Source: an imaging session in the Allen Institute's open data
# The picture a mouse ignores, and what its visual cortex does between flashes

A mouse has learned to lick for water whenever a flashing picture is replaced by a different one. For seven of her eight pictures she seldom misses. When the eighth arrives she usually runs straight on. Yet her primary visual cortex identifies that picture every time and marks it as a change.

This blind spot is a natural experiment, because it shows the cortex registering a change without the braking, licking and drinking that normally follow. Together with a dense view of about 3,500 neurons in one column, it reveals a division of labour by depth. A thin middle band responds first. The cells above it favour change. The cells below it are the busiest. Some grow active while the screen is blank, a few in a way that identifies the picture just seen, and many shut down when the mouse acts.

## The circuit and the experiment

In the standard account of primary visual cortex, the thalamus drives layer 4, layer 4 drives the sparsely active layers 2 and 3, and the busier layer 5 sends results to the rest of the brain. Inhibitory neurons and the animal's state adjust each stage.

This six-month-old female carried a calcium indicator, jGCaMP8s, in excitatory and inhibitory neurons alike, concentrated in their cell bodies. A two-photon microscope followed 3,527 neurons in eight stacked planes, each 400 µm wide, at nominal depths of 37 to 311 µm. Activity is given as the percentage change in a cell's fluorescence (ΔF/F).

For an hour, natural pictures flashed for 250 ms, separated by 500 ms of grey. Each picture repeated several times before changing. A lick just after the change earned water, while a premature lick restarted the wait. At this late stage of training, 177 flashes were also skipped, stretching the grey to 1.25 s. Five minutes of plain grey came before and after the task, and a 30-second film was shown ten times at the end. The mouse ran on a disc for 90% of the task.

The usual results held. Some 58% of neurons were strongly excited by at least one picture (a rise above 10%), and 70% of those by only one or two. The population identified the picture on 99.9% of held-out flashes, and responded more to a change than to a repeat. All measurements below come from this one session.

## The cortex reports a change that the mouse does not act on

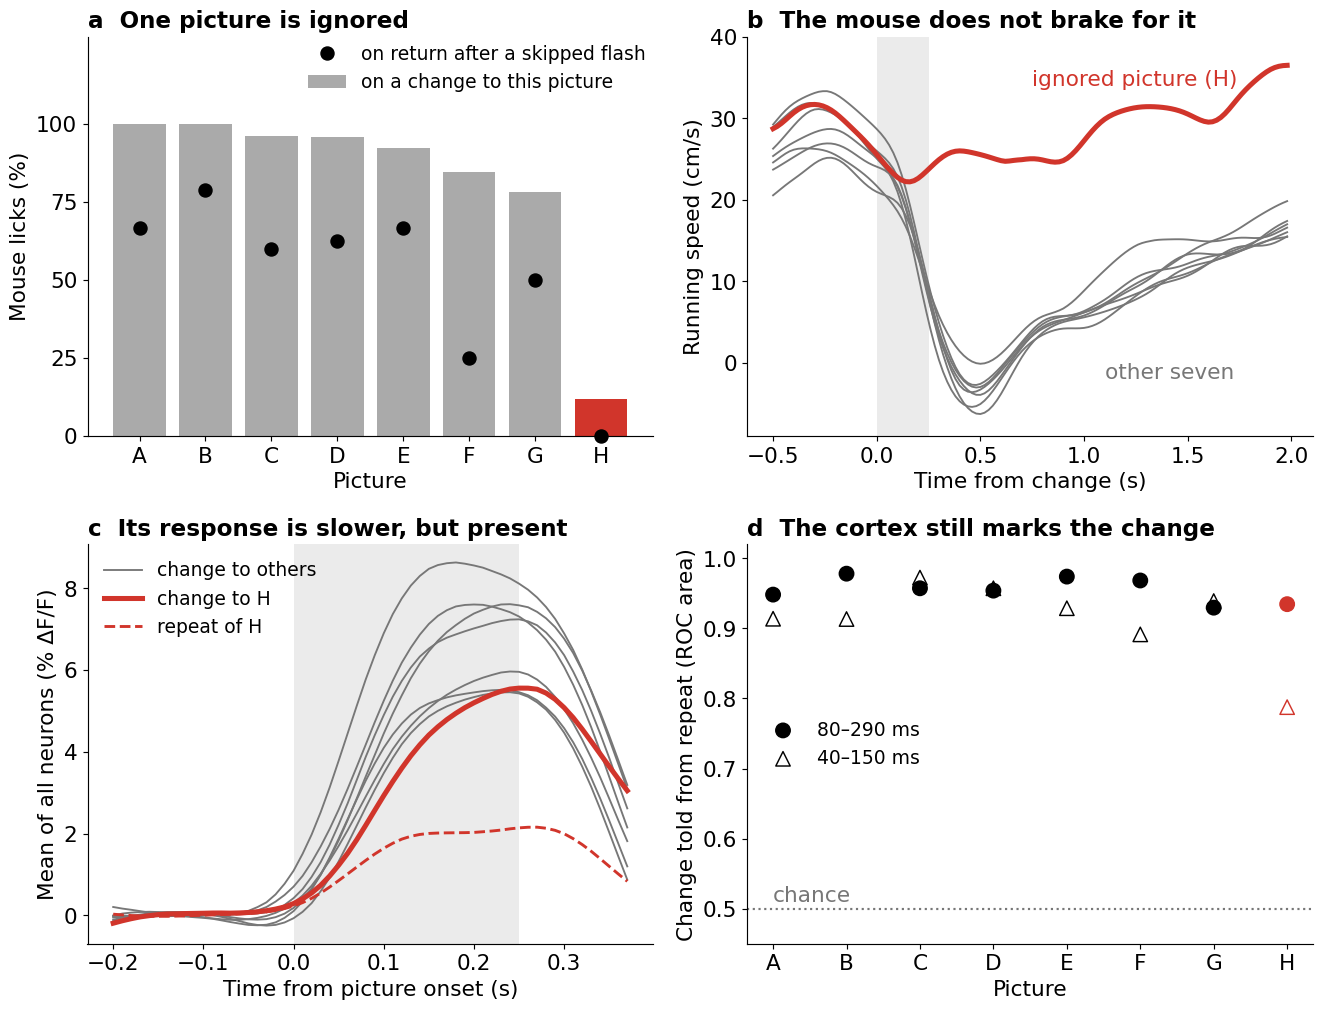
The mouse caught 165 of 178 changes to seven of the pictures (93%), typically licking after 0.5 s. She also guessed, licking on 10 of 29 sham changes in which the picture stayed the same. Yet she caught only 3 of 25 changes to the eighth picture, called H here (panel a). She did not even brake for it (panel b). These were not spells of inattention: she answered 24 of the 25 changes just before, and 20 of 24 changes away from H.

Her mistakes had the same blind spot. When one of the other pictures returned after a skipped flash, she often treated it as new, licking on 49 of 81 occasions (60%), against 13% for ordinary repeats. When H returned, she licked on none of 13.

The neurons had no such blind spot. A change to H strongly excited 274 of them and raised the population's mean activity by 4.9%, compared with 2.1% for a repeat of H. Three pictures that she caught 92–100% of the time evoked barely more, 5.3–5.6% (panel c, where smoothing makes the traces seem to rise before onset). A pattern of activity that distinguished changes from repeats for the other seven pictures also worked for H. It scored 0.94, on a scale where 0.5 is chance and 1 is perfect, against 0.93–0.98 for the rest (panel d).

One result points the other way. H was the weakest of the eight pictures, and its change signal developed late. Between 40 and 150 ms after onset it raised mean activity by only 2.6%, against 3.4–6.8% for the others, and the change score was 0.79, against 0.89–0.97. Even the returning pictures that fooled her into licking raised early activity more, by about 3.7%, although their pattern was less like a change. A simple threshold on the earliest response therefore remains a possible explanation of the blind spot.

The change signal itself probably comes from adaptation: repetition weakens the pathway for the current picture, so a new picture finds fresh synapses. A published model built on depressing synapses reproduces licking after skipped flashes and, in part, unequal detection of different pictures (PLoS Computational Biology, 2021; PMC8480767). Why H fails is a guess. The circuits that trigger braking may respond only to a fast first volley. Alternatively, the neurons that prefer H may never have become linked to the action, a failure that would sustain itself because H so seldom earns water.

## A thin band responds first, and the cells above it favour change

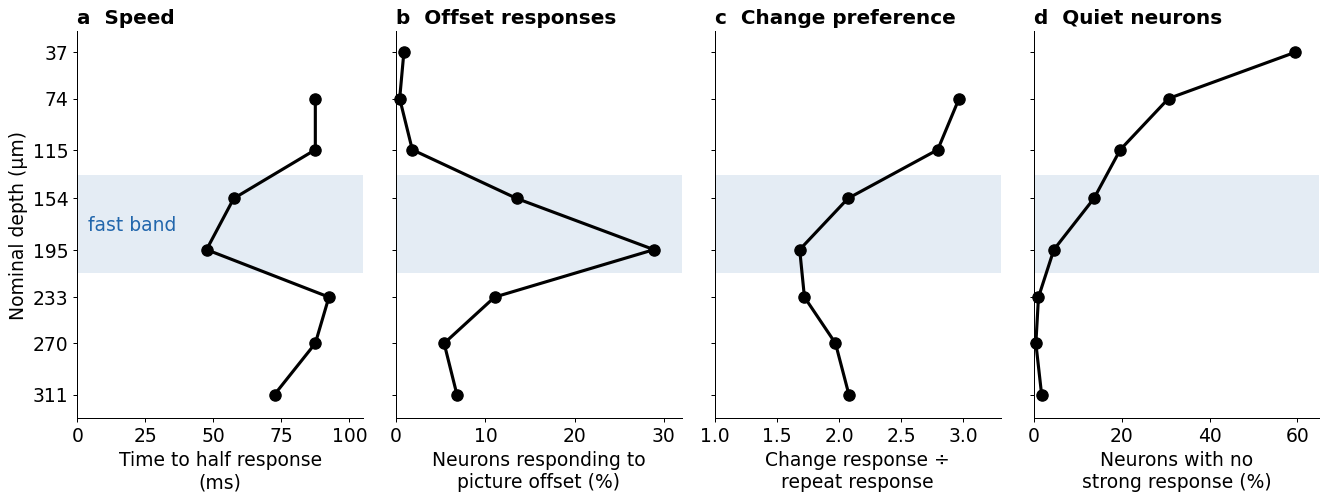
Neurons at 195 µm reached half their response about 50 ms after a picture appeared, and those at 154 µm after about 60 ms. Neurons just above and just below this fast band took about 90 ms (panel a). The band's lead held for all eight pictures, and the timing of the planes agreed to about 5 ms.

The band also reported the picture's disappearance. At 195 µm, 29% of neurons gave a distinct offset response, against fewer than 2% at 74–115 µm (panel b). But its preference for change was modest. Its responsive cells at 195 µm answered a change 1.7 times as strongly as a repeat, whereas those at 74–115 µm answered 2.8 to 3.0 times as strongly (panel c). Deeper cells had ratios of 1.7 to 2.1. The preference for change thus grows towards the surface. Adaptation may accumulate at each synapse on the way up, or a high firing threshold in the upper cells may magnify the same difference in input.

Early responses to both onset and offset are what direct thalamic input should produce, so the band looks like layer 4. The cell bodies fit this reading: their cross-sections were 85–91 µm² from 74 to 233 µm deep, then grew to 134 µm² at 311 µm, as if entering layer 5. The surprise is that these depths would ordinarily be assigned mostly to layers 2 and 3. The cortex may be thin or compressed here, or the nominal depths may be too small. The layer names are an inference, with no anatomical marker to confirm them.

## Quiet neurons live near the surface

About 28% of neurons showed no strong response to the pictures, their offsets or the skipped flashes. More than half of these (56%) followed the film reliably, so they had mainly lacked a suitable stimulus.

That left 435 neurons, 12% of the total, with no strong response to anything shown. They made up 59% of the sparse cells at 37 µm and 31% at 74 µm, but only 1% from 233 µm down (panel d above). Counting fainter responses to the film cuts the total to about 5% but keeps the gradient. Noisier signals at depth would have produced the opposite trend, although blur there may lend a cell some of its neighbours' activity.

Most were demonstrably alive: 71% produced at least five large calcium transients. They were somewhat dimmer than other cells, and 63% carried a faint flash-locked signal, which could be their own or spill from neighbours. The likely explanation is that superficial neurons sit far below threshold and need a closely matching stimulus, while almost every deep neuron is moved by something.

## Pictures hold down a population that rises in the grey

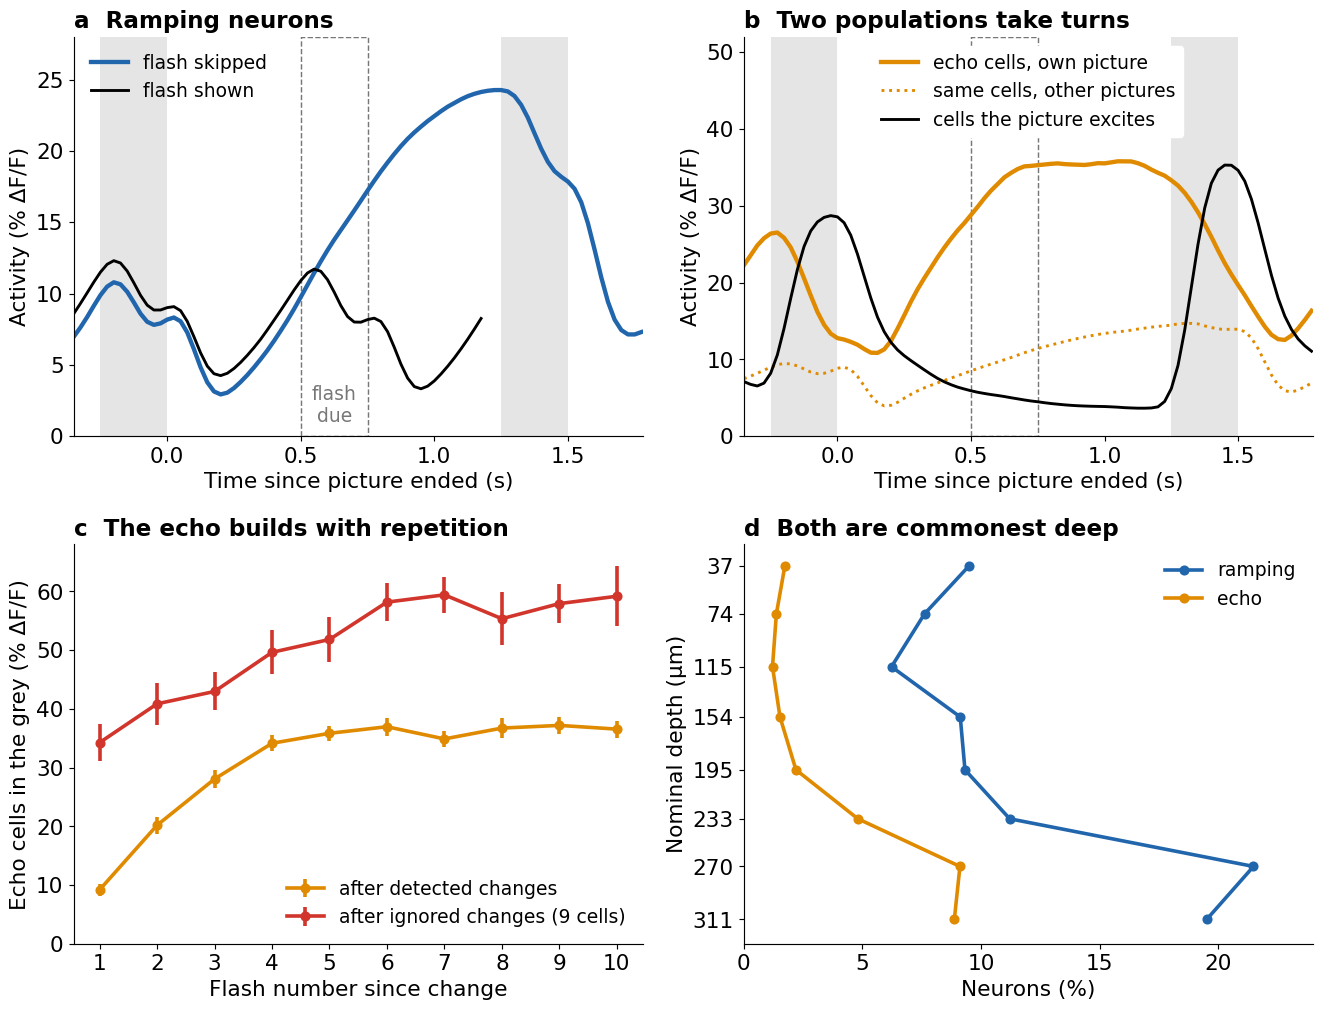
Suppression was common. The activity of 29% of neurons fell by more than 5% during at least one picture. Skipped flashes showed what happens when the pictures let up. A group of 401 neurons (11%) climbed through the long grey, from about 3% to 24%, until the next picture cut them off (panel a; shading marks the pictures). These ramping neurons made up 21% of cells at 270–311 µm and 7% at 74–115 µm (panel d). They ramped at slow and fast running speeds, and when the mouse was not licking.

As a group they did not signal surprise. Their climb began about 0.2 s after every picture ended, whether or not the next would be skipped. It passed the moment when the flash was due with little change in slope, 25 percentage points per second before and 28 after. Fewer than one in ten clearly accelerated. The climb also overshot: in the minutes of plain grey after the task, their fluorescence settled only about 60% of the way up the ramp. The simplest mechanism is that each picture recruits inhibition, from which these cells recover with a rebound.

Other work has found such ramps in VIP inhibitory neurons when pictures are familiar (Garrett and colleagues, 2020; PMC7043888), and electrode recordings show them running uninterrupted through omissions (Science Advances, 2025; PMC12094227). The ramping cells here are probably too numerous and too deep to be mainly VIP neurons, although their types are unknown.

## Some deep neurons echo the picture that has gone

The grey screen was always the same, but the activity it revealed was not. A set of 131 neurons (3.7%) became active in the long gap after a particular picture; shuffling the pictures' labels yielded at most six. Call them echo cells. All but one echoed a single picture, and seven of the eight pictures had such cells, including H. On held-out gaps, echo cells reached 35% after their own picture and 12% after the others, and they held that level until the next flash (panel b above). They made up 9% of neurons at 270–311 µm and about 2% or fewer from 195 µm up. Fifty-seven of them also counted as ramping neurons.

Echo cells are defined by a rise after the picture ends, which sets them apart from a fading remnant of the visual response. Another hundred or so cells were picture-specific in the gap without that rise, most of them cells that the picture had excited. In 83 of the 131 echo cells, activity actually fell while their own picture was on. The cells that the picture excited, taken together, sank to about 4% in the gap and stayed there when the flash was due. Two populations took turns representing the same picture, one in its presence and one in its absence.

Between 0.6 and 1.0 s after a picture ended, the population's inferred firing still identified it in about 70% of gaps, where chance is 12.5%. Running and licking did not account for this. The echo cells were only the most conspicuous part of a widespread trace: without them the figure was still 65%, and the planes from 195 µm up gave 63% on their own. The electrode study cited above could not recover picture identity during omissions. A faint, scattered signal may be easier to find with thousands of cells recorded in one place, though lingering calcium may also contribute.

The pattern in the gap was only partly that of the picture itself. A readout based on firing during the pictures, 97% correct there, managed 22% in the gap, or about 45% after allowing for the overall difference between picture and grey. Because the picture just seen was also the one expected next, this trace need not be a prediction.

The echo grew over the first four to six flashes of a picture (panel c above). Much of that growth after detected changes probably reflects recovery from the suppression described next. It also occurred after ignored changes, from 34% to 58%, but that rests on nine cells and could partly be accumulating calcium.

Very brief gratings are known to leave delayed, orientation-selective activity in mouse visual cortex, although that effect was not evident after flashes as long as these (Funayama and colleagues, 2015; PMC4537103). A plausible source of the echo is rebound from picture-specific inhibition, or a negative afterimage inherited from the retina and thalamus. It could serve as a short memory, but nothing here shows that the mouse uses it. H had echo cells and was ignored all the same.

## Acting shuts down busy cells, most of them deep

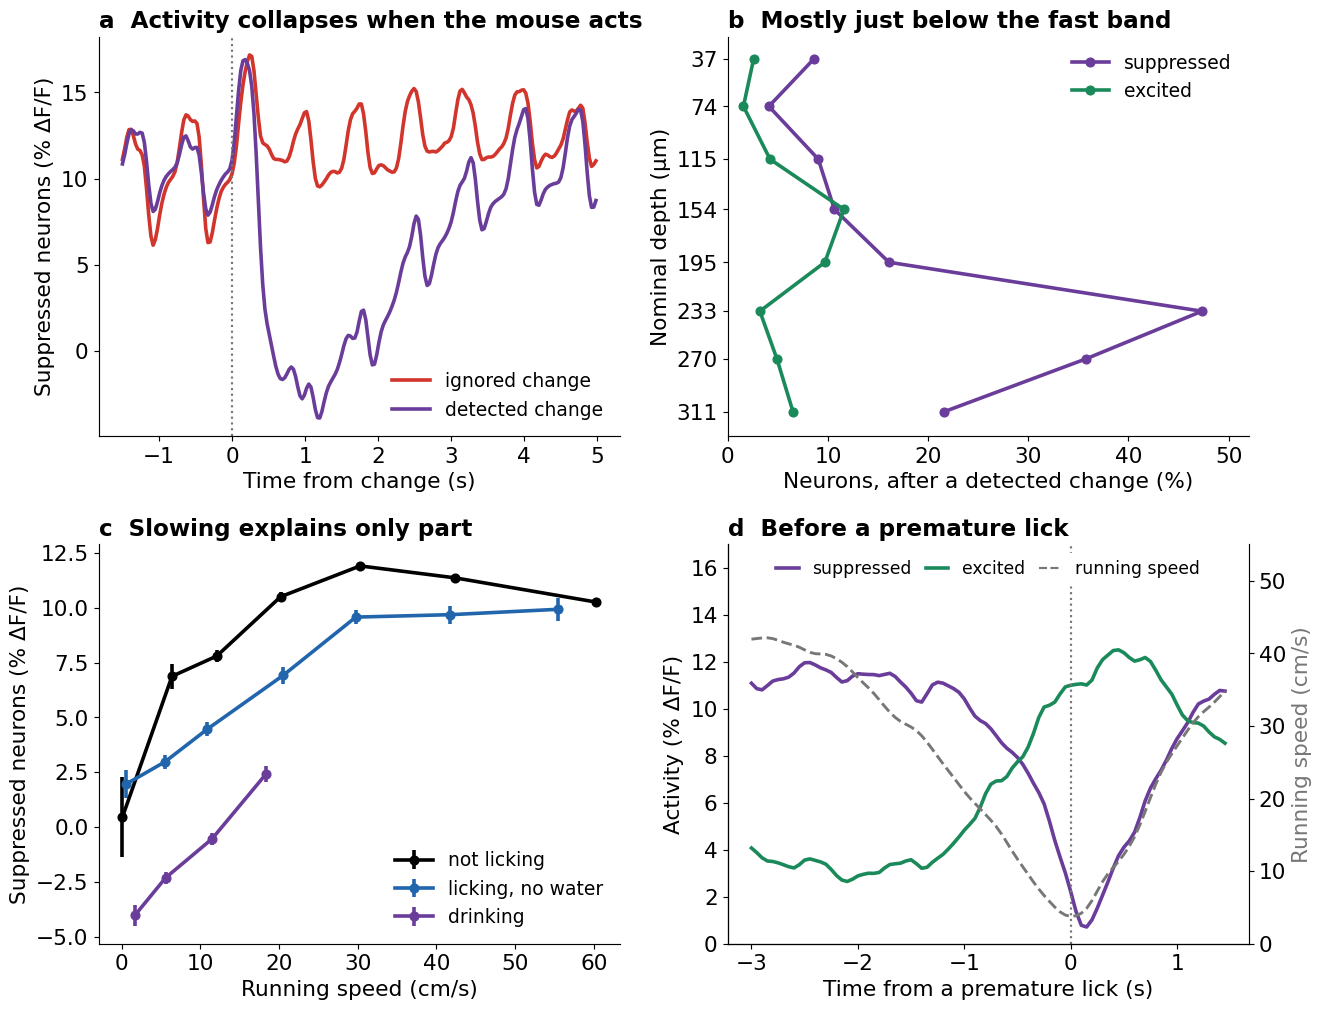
After a detected change, 712 neurons (20%) lost activity while 207 (6%) gained it. The suppressed cells fell from about 11% to their baseline or just below. The fall began roughly 0.35 s after the change, as the mouse braked and before her typical first lick, and recovery took until about 4 s (panel a). It involved 47% of neurons at 233 µm and 36% at 270 µm, but only 4% at 74 µm (panel b). That profile largely reflects which cells had activity to lose. Among busy cells, those averaging above 7% beforehand, 58% were suppressed at 233–270 µm and 44% at 74–115 µm.

The ignored picture indicates that the change itself is not the cause. These same cells responded to the arrival of H just as strongly, and then carried on undiminished.

Slowing explained only part of the fall (panel c). The suppressed cells averaged 11.2% during fast running. At a slow walk they averaged 7.6% without licking, 3.7% during unrewarded licking and −1.4% during drinking. Reward and licking cannot be separated, since she licked twice as much when drinking, and the few complete standstills without licking also brought low activity. Brain movement is an unlikely explanation, because the effect was so lopsided in sign and largely spared inactive cells. Nor was it spill from the surrounding tissue, where the loss was only about a fifth as large.

Acting also weakened responses to pictures, in a way that can masquerade as adaptation. After a detected change, picture-driven neurons answered the second flash with only 20% of their first response, and then partly recovered. After an ignored change they kept 55%. The upper cells showed the same contrast, keeping 11% against 38% at 74–115 µm. Although the comparison involves different pictures, it suggests that much of the steep drop after a change belongs to the animal's action.

A reasonable guess is that activity throughout the column depends on a steady drive from the thalamus or from neuromodulators, which is withdrawn when the mouse turns from watching to drinking. Active inhibition would look the same. Pupil size and eye position were not available, so a contribution from the eyes remains possible.

## Premature licks are prepared a second or two ahead

The mouse often licked when nothing had changed, cutting short about two-thirds of trials. Before 213 such licks, she slowed from 42 cm/s three seconds ahead to 21 cm/s one second ahead, and had almost stopped when her tongue came out. Some slowing came with waiting alone, but over equally long waits without a lick she slowed only from 41 to 26 cm/s. The suppressed and excited cells began to shift about a second before the lick, the first falling and the second rising (panel d above).

Cortical activity before a flash accordingly predicted a premature lick well, scoring 0.85 on the same scale as before. But running and elapsed time alone scored 0.87, and adding the neurons raised that only to 0.89. The cortex mostly reflected a preparation already visible in her legs.

Nor did the neurons report a false change. The repeated flash preceding a premature lick evoked a smaller mean response than other repeats, 0.6% against 2.6%, and its pattern was no more like a change. The weak response mostly went with her low speed, since repeats seen at a slow walk without a lick evoked only 0.8%. One guess is that these licks come from an internal estimate, formed elsewhere in the brain, that a change is overdue.

In this mouse, then, the cortical change signal and the lick came apart in both directions. She often licked without the signal after a few seconds of waiting, and she ran past the signal when it came from picture H. Whether that blind spot lasts from day to day, and whether the echo cells are a product of training, would take further sessions to learn.

